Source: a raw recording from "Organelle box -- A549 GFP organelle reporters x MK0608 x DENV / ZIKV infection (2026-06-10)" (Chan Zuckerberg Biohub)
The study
Live A549 human lung adenocarcinoma cells carrying a GFP organelle marker and an mCherry virus reporter are imaged with or without dengue or Zika virus, and with the replication inhibitor MK-0608 or its solvent DMSO. The collection allows organelles and infection reporter to be compared across these conditions.

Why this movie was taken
It is one of 16 fields with this marker in the dengue plus DMSO (no antiviral) condition; nobody chose it for what it shows. Top left: GFP-TOMM20, mitochondrial outer membrane. Top right: label-free phase, one plane. Bottom left: mCherry pAL40, a dengue infection sensor; from general knowledge, such sensors are anchored in the endoplasmic reticulum and change location when the viral protease cuts them. Bottom right: merge, GFP green, mCherry magenta. Spinning-disk confocal, 0.352 µm per pixel. Four frames, 0, 6, 12 and 18 h after the first; filming began a few hours after virus was added, exact delay and dose not given. GFP is a maximum projection that may miss part of the cells' depth. Gamma is 0.7, bright parts can saturate, and bleaching, drift and focus are uncorrected. Cells can move, divide or detach unseen between frames.

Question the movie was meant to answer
Do the sensor's distribution, the mitochondria and the cells change over 18 h in dengue-exposed cells without antiviral, and if so, how and when?

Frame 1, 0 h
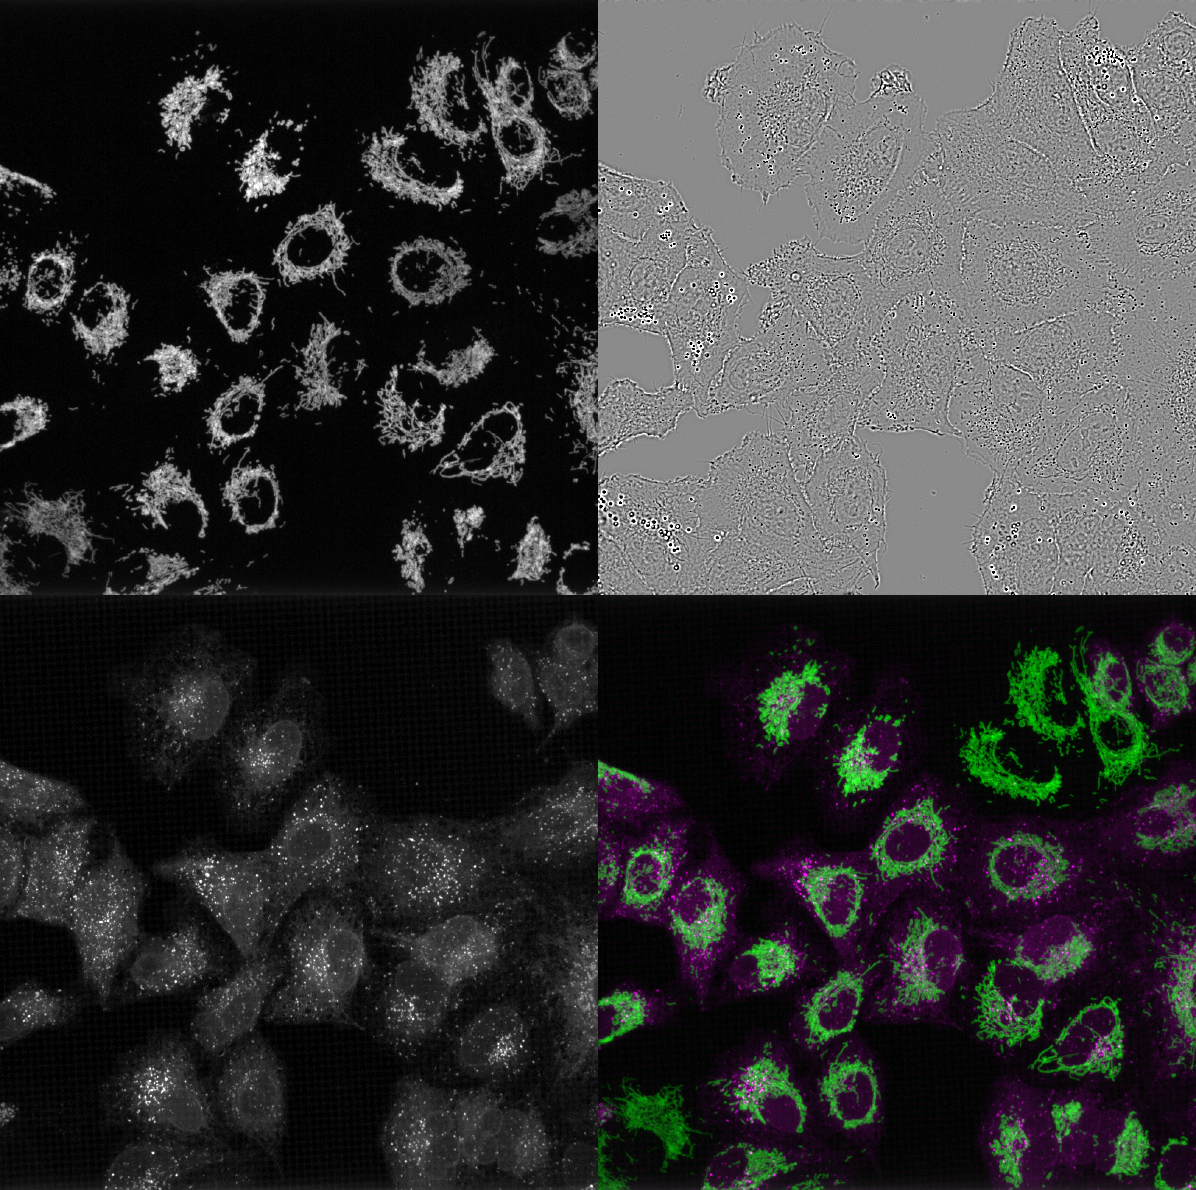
These A549 cells are a lung epithelial line that dengue can infect. The virus copies its RNA on remodelled endoplasmic reticulum, where its NS2B-NS3 protease cuts the viral polyprotein and some host proteins. An ER-anchored sensor should stay in the cytoplasm until that protease frees its mCherry, in a published design to enter the nucleus (PMC9640912), although pAL40's exact design is not given here. Mitochondria touch the ER and carry MAVS, an antiviral signalling protein, and other studies report that dengue either elongates or fragments them. Without antiviral, replication is free to proceed.

At this point most cells are spread, attached and in contact, with no widespread rounding. TOMM20 outlines mitochondria as dense tubular networks that ring the nucleus or gather on one side, with short separate pieces farther out, so the networks are largely intact. The sensor forms a fine cytoplasmic mesh and rims several nuclei, as an uncut ER-anchored protein should, plus puncta near the nucleus, probably lysosomes holding mCherry or sensor aggregates. Some nuclei match or slightly exceed their surrounding cytoplasm, but uninfected cells carrying this sensor look much the same, so little cleavage need have happened yet. The rims also reveal nuclei divided into several lobes in at least one cell, so lobing predates any clear sensor response. A few TOMM20-positive cells show almost no sensor, so they can report infection poorly or not at all. Phase-bright-centred vesicles or droplets crowd some cells, as they do in uninfected fields.

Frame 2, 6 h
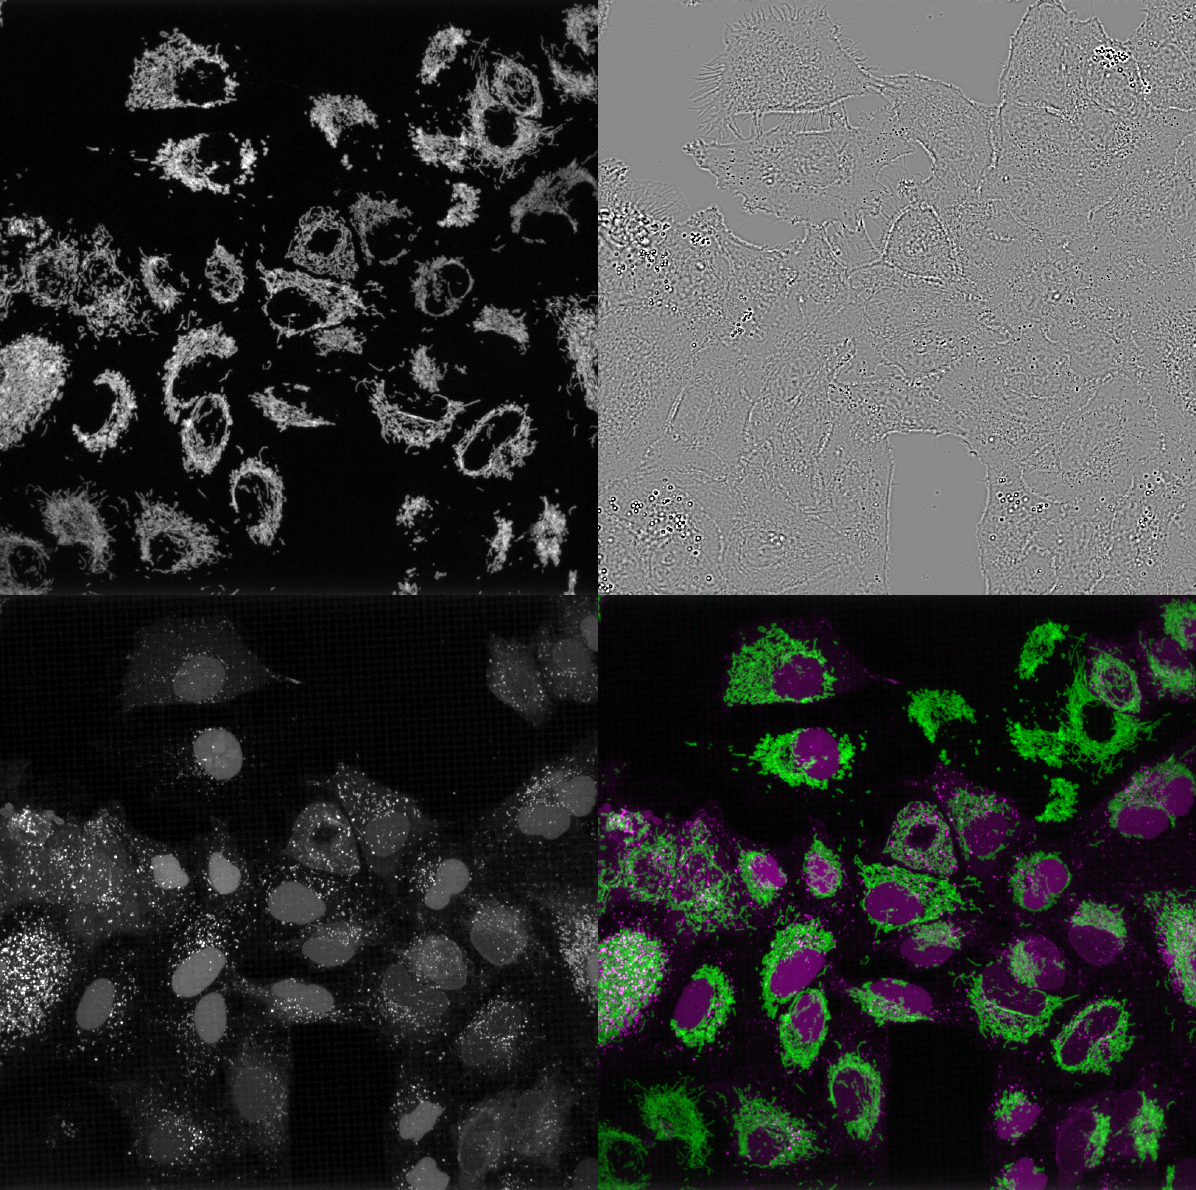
Over these 6 h the sensor has moved into the nucleus in many cells, the change expected if dengue protease is cutting it from its ER anchor and freeing mCherry for import. That would mean viral protein is being made and processed. Roughly half or more of the sensor-positive cells now have evenly filled nuclei clearly brighter than their cytoplasm, which has dimmed to a faint haze with puncta. Uninfected fields filmed at the same times show no such filling, so leakage, cell thickness or time in culture alone cannot explain it.

The response is uneven. Several cells have only slightly brighter nuclei, or none, so they are probably uninfected or at an earlier stage. A central triangular cell is a different case: it has drawn in its edges, mitochondria and sheets of sensor surround a small ragged dark core, and no smooth nuclear rim remains. Dividing cells in uninfected fields look the same, so it is probably in mitosis, with condensed chromosomes excluding the ER-bound sensor. Cells with nuclear sensor mostly retain tubular mitochondria around the nucleus. Shorter, rounder pieces appear in one such cell but also in cells lacking sensor, so fragmentation does not track cleavage. Cells have moved and spread into several gaps. One granular, blebbing cell at the left edge is probably dying, but there is no widespread rounding, so most sensor changes come before obvious damage.

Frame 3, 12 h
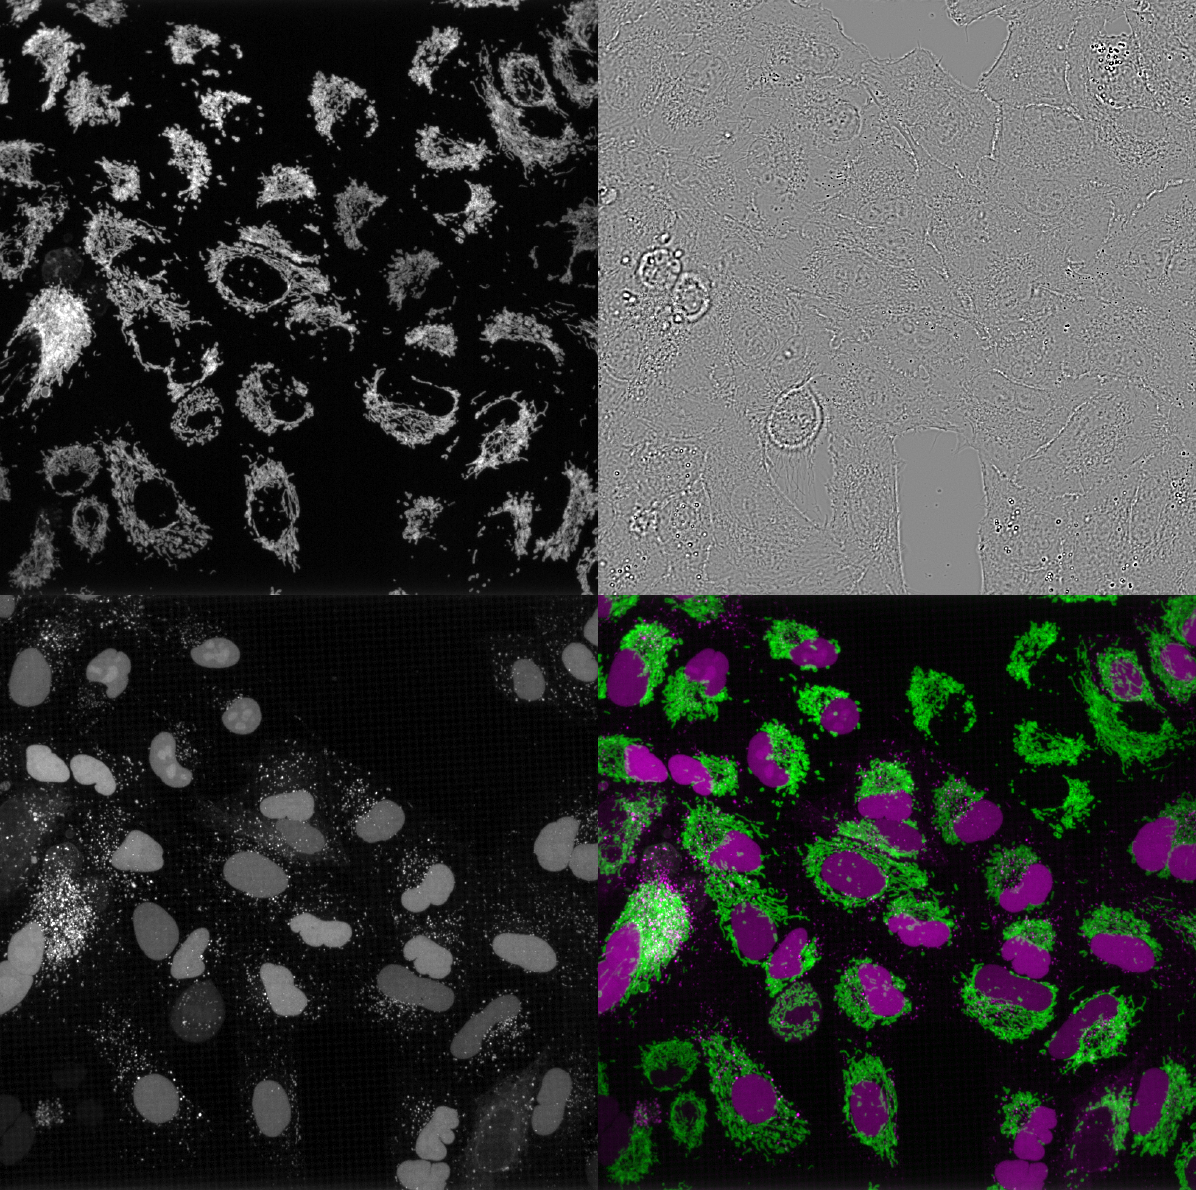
Sensor cleavage has probably spread through most of the culture: almost every sensor-positive cell now holds mCherry in the nucleus, and the cytoplasm between puncta is nearly empty. Even some very sensor-poor cells at the lower left now show faint nuclear mCherry. A few cells, such as one near the lower right and one at the left edge, still keep diffuse cytoplasmic sensor, so infection probably remains unsynchronised. Near where the central cell was probably dividing there is now a close pair of cells, possibly its daughters, both with nuclear sensor.

Filled nuclei now reveal many kidney-shaped or lobed outlines, with mitochondria and puncta gathered beside the indentation. In Zika infection elsewhere, actin, microtubules and vimentin gather around the nucleus (PMC10766649), which could help dent it. But lobed nuclei were present at 0 h and occur in uninfected fields, and the sensor simply makes them easier to see, so shape alone does not mark replication. Sensor-poor cells also have one-sided mitochondria. Tubules persist, without general fragmentation.

Cells have closed most of the upper gap. Few have rounded. One, tethered by retraction fibres, has sensor spread evenly through the whole cell and mitochondria around a clear centre, so it is probably in mitosis: when the nuclear envelope breaks down, freed mCherry disperses again. Two phase-bright round bodies at the left, with almost no marker, are more likely dying cells or their remains. Most cells thus stay attached, and some apparently still divide, despite probable infection.

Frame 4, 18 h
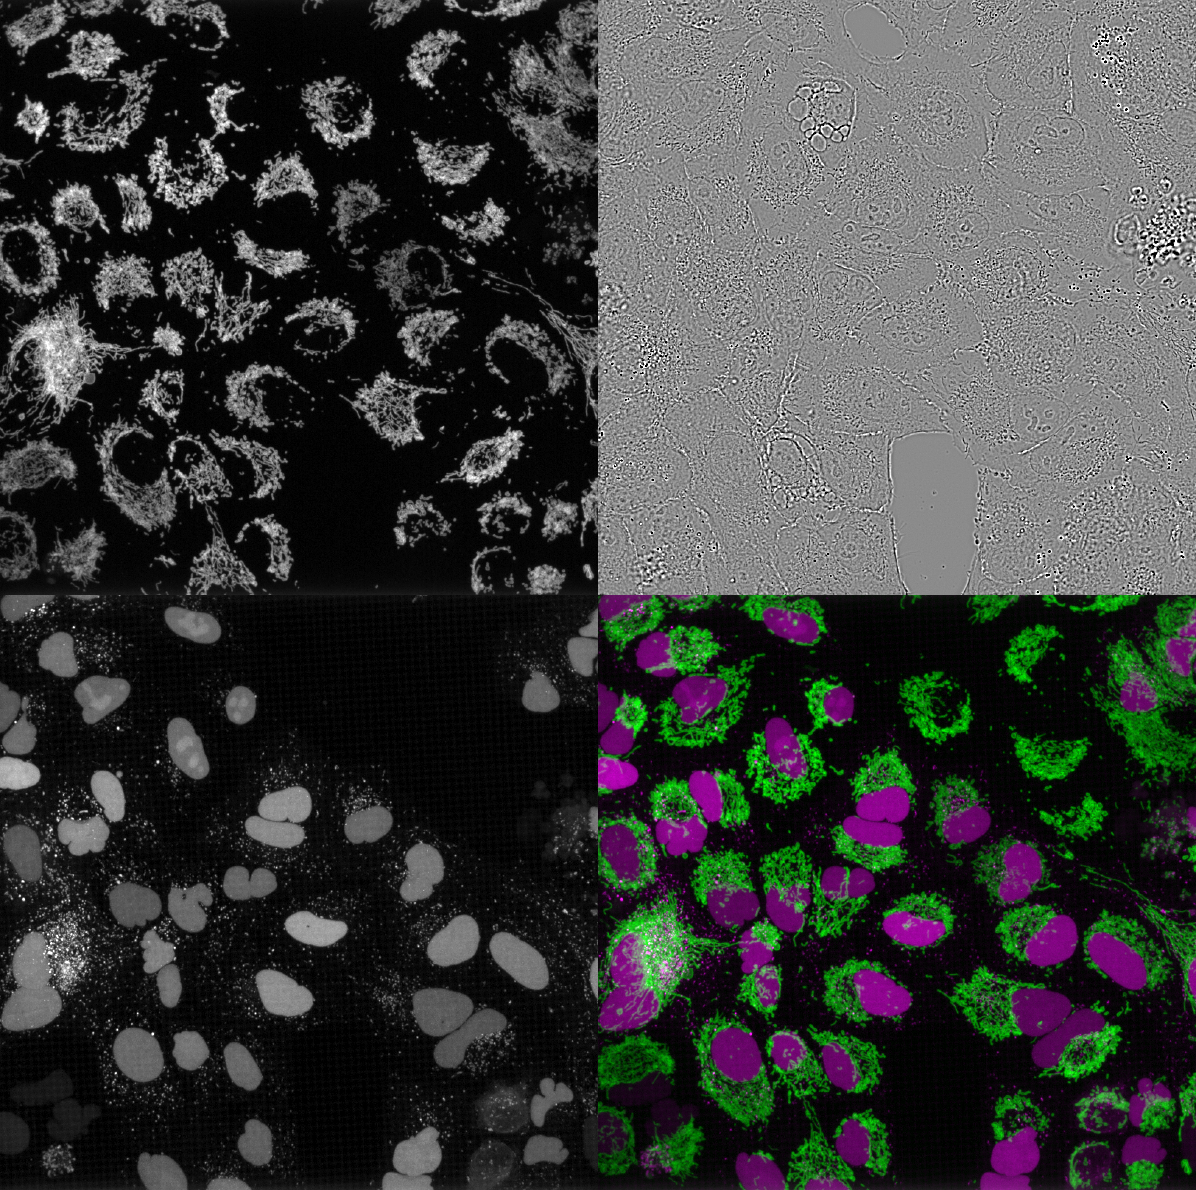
By 18 h the spread of the sensor response has largely plateaued, but mCherry is still accumulating: nuclei that can be matched to 12 h are typically about 20% brighter. That is more than persistence of already cleaved mCherry would give, and fits continuing cleavage and import, probably by dengue protease. Two small cells at the lower right keep diffuse cytoplasmic sensor. They lie where one larger such cell was, so they may be its daughters, still at an early stage or uninfected. Where the cell with dispersed sensor had rounded, two neighbouring cells now have filled nuclei, which fits a completed division and re-import.

Nuclear shape varies. Several nuclei are deeply lobed, yet some dented at 12 h have smoothed, so the dents can reverse. Mitochondria stay mostly tubular and often form arcs or rings beside the nucleus, also in sensor-poor cells.

Damage remains local. One cell with nuclear sensor has filled with large clear vacuoles, probably swollen ER or endosomes. At the right edge a granular clump with faint sensor and dim, rounded, scattered mitochondria is probably a dying cell. Isolated granular or rounded cells also occur in uninfected fields, so this death cannot be pinned on dengue. Neighbours still narrow the upper gap, so sensor relocation precedes any widespread cell loss. Uninfected fields keep cytoplasmic sensor over the same 18 h, so the relocation itself does depend on infection.

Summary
Dengue copies its RNA on rebuilt endoplasmic reticulum, where its protease cuts the viral polyprotein. An ER-anchored sensor cut by that protease would release mCherry to the nucleus, so nuclear mCherry probably reports viral protein at work. At 0 h the cells are spread and the sensor forms an ER-like mesh, nuclear rims and puncta, much as in uninfected cells. By 6 h roughly half or more of the sensor-positive cells have clearly filled nuclei, while others are intermediate or unfilled. By 12 h nearly all have nuclear mCherry and a depleted diffuse cytoplasmic pool. At 18 h this pattern persists, matched nuclei are typically about 20% brighter, and a few cells remain late or non-responding. Mitochondria stay largely tubular, although some networks look shorter or grainier and many gather on one side of the nucleus. Many filled nuclei look dented or lobed, but lobed nuclei are already present at 0 h. Most cells remain attached and close the upper gap, and two probably enter mitosis, at 6 and 12 h. Damage stays local: a blebbing cell at 6 h, two rounded bodies at 12 h, then one vacuolated cell and a granular, probably dying clump at 18 h.

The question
The movie answers it largely for the sensor. Comparing 0 with 6 h shows the onset, 6 with 12 h the spread through the culture, and 12 with 18 h a plateau in the number of responding cells while signal still builds. Two uninfected DMSO fields show no comparable nuclear filling over 18 h, so the change depends on infection and fits protease activity. In another study, dengue-driven translocation of such a reporter began about 8 h after infection (PMC9640912), but six-hour gaps cannot time individual cells here. In two dengue fields with MK-0608 the nuclei fill later, few by 6 h, many partly by 12 h and most by 18 h, so the inhibitor appears to delay relocation rather than abolish it. Mitochondria change position and local shape, with no consistent fragmentation or elongation; length and branching overlap those of uninfected fields. This does not exclude reduced fusion, which was reported in dengue-infected A549 cells (PMC4696832). Fields of one well are not independent replicates, and without an infection stain the movie cannot show how much virus replicates, or that dengue caused the nuclear shapes or the few deaths.

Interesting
First, many filled nuclei are kidney-shaped or lobed, often with mitochondria and puncta beside the dent (6 to 18 h). Infection could add to this, but lobed nuclei occur at 0 h and without virus; in uninfected breast cancer cells vimentin gathers at such concavities (PMC11647624). Imaging a lamin marker in mock, dengue and MK-0608 cells would show whether infection changes how often they occur.

Second, some nuclei, mainly in the upper left, contain brighter mCherry patches (12 and 18 h), possibly nucleoli. Freed sensor may bind there, perhaps through a basic import sequence. Similar patches occur in a dengue field with MK-0608 at 18 h. I am sure of the patches but not their identity; fibrillarin staining and an uncleavable or import-mutant sensor would help.

Third, cells almost close the upper gap, yet a straight-sided lower gap loses only about a quarter of its area from 6 to 18 h. Local adhesion or a surface defect may slow them; impaired migration alone fits poorly, since cells elsewhere advance. The contrast is clear, the explanation speculative. Matrix staining and recoating the surface would test it.

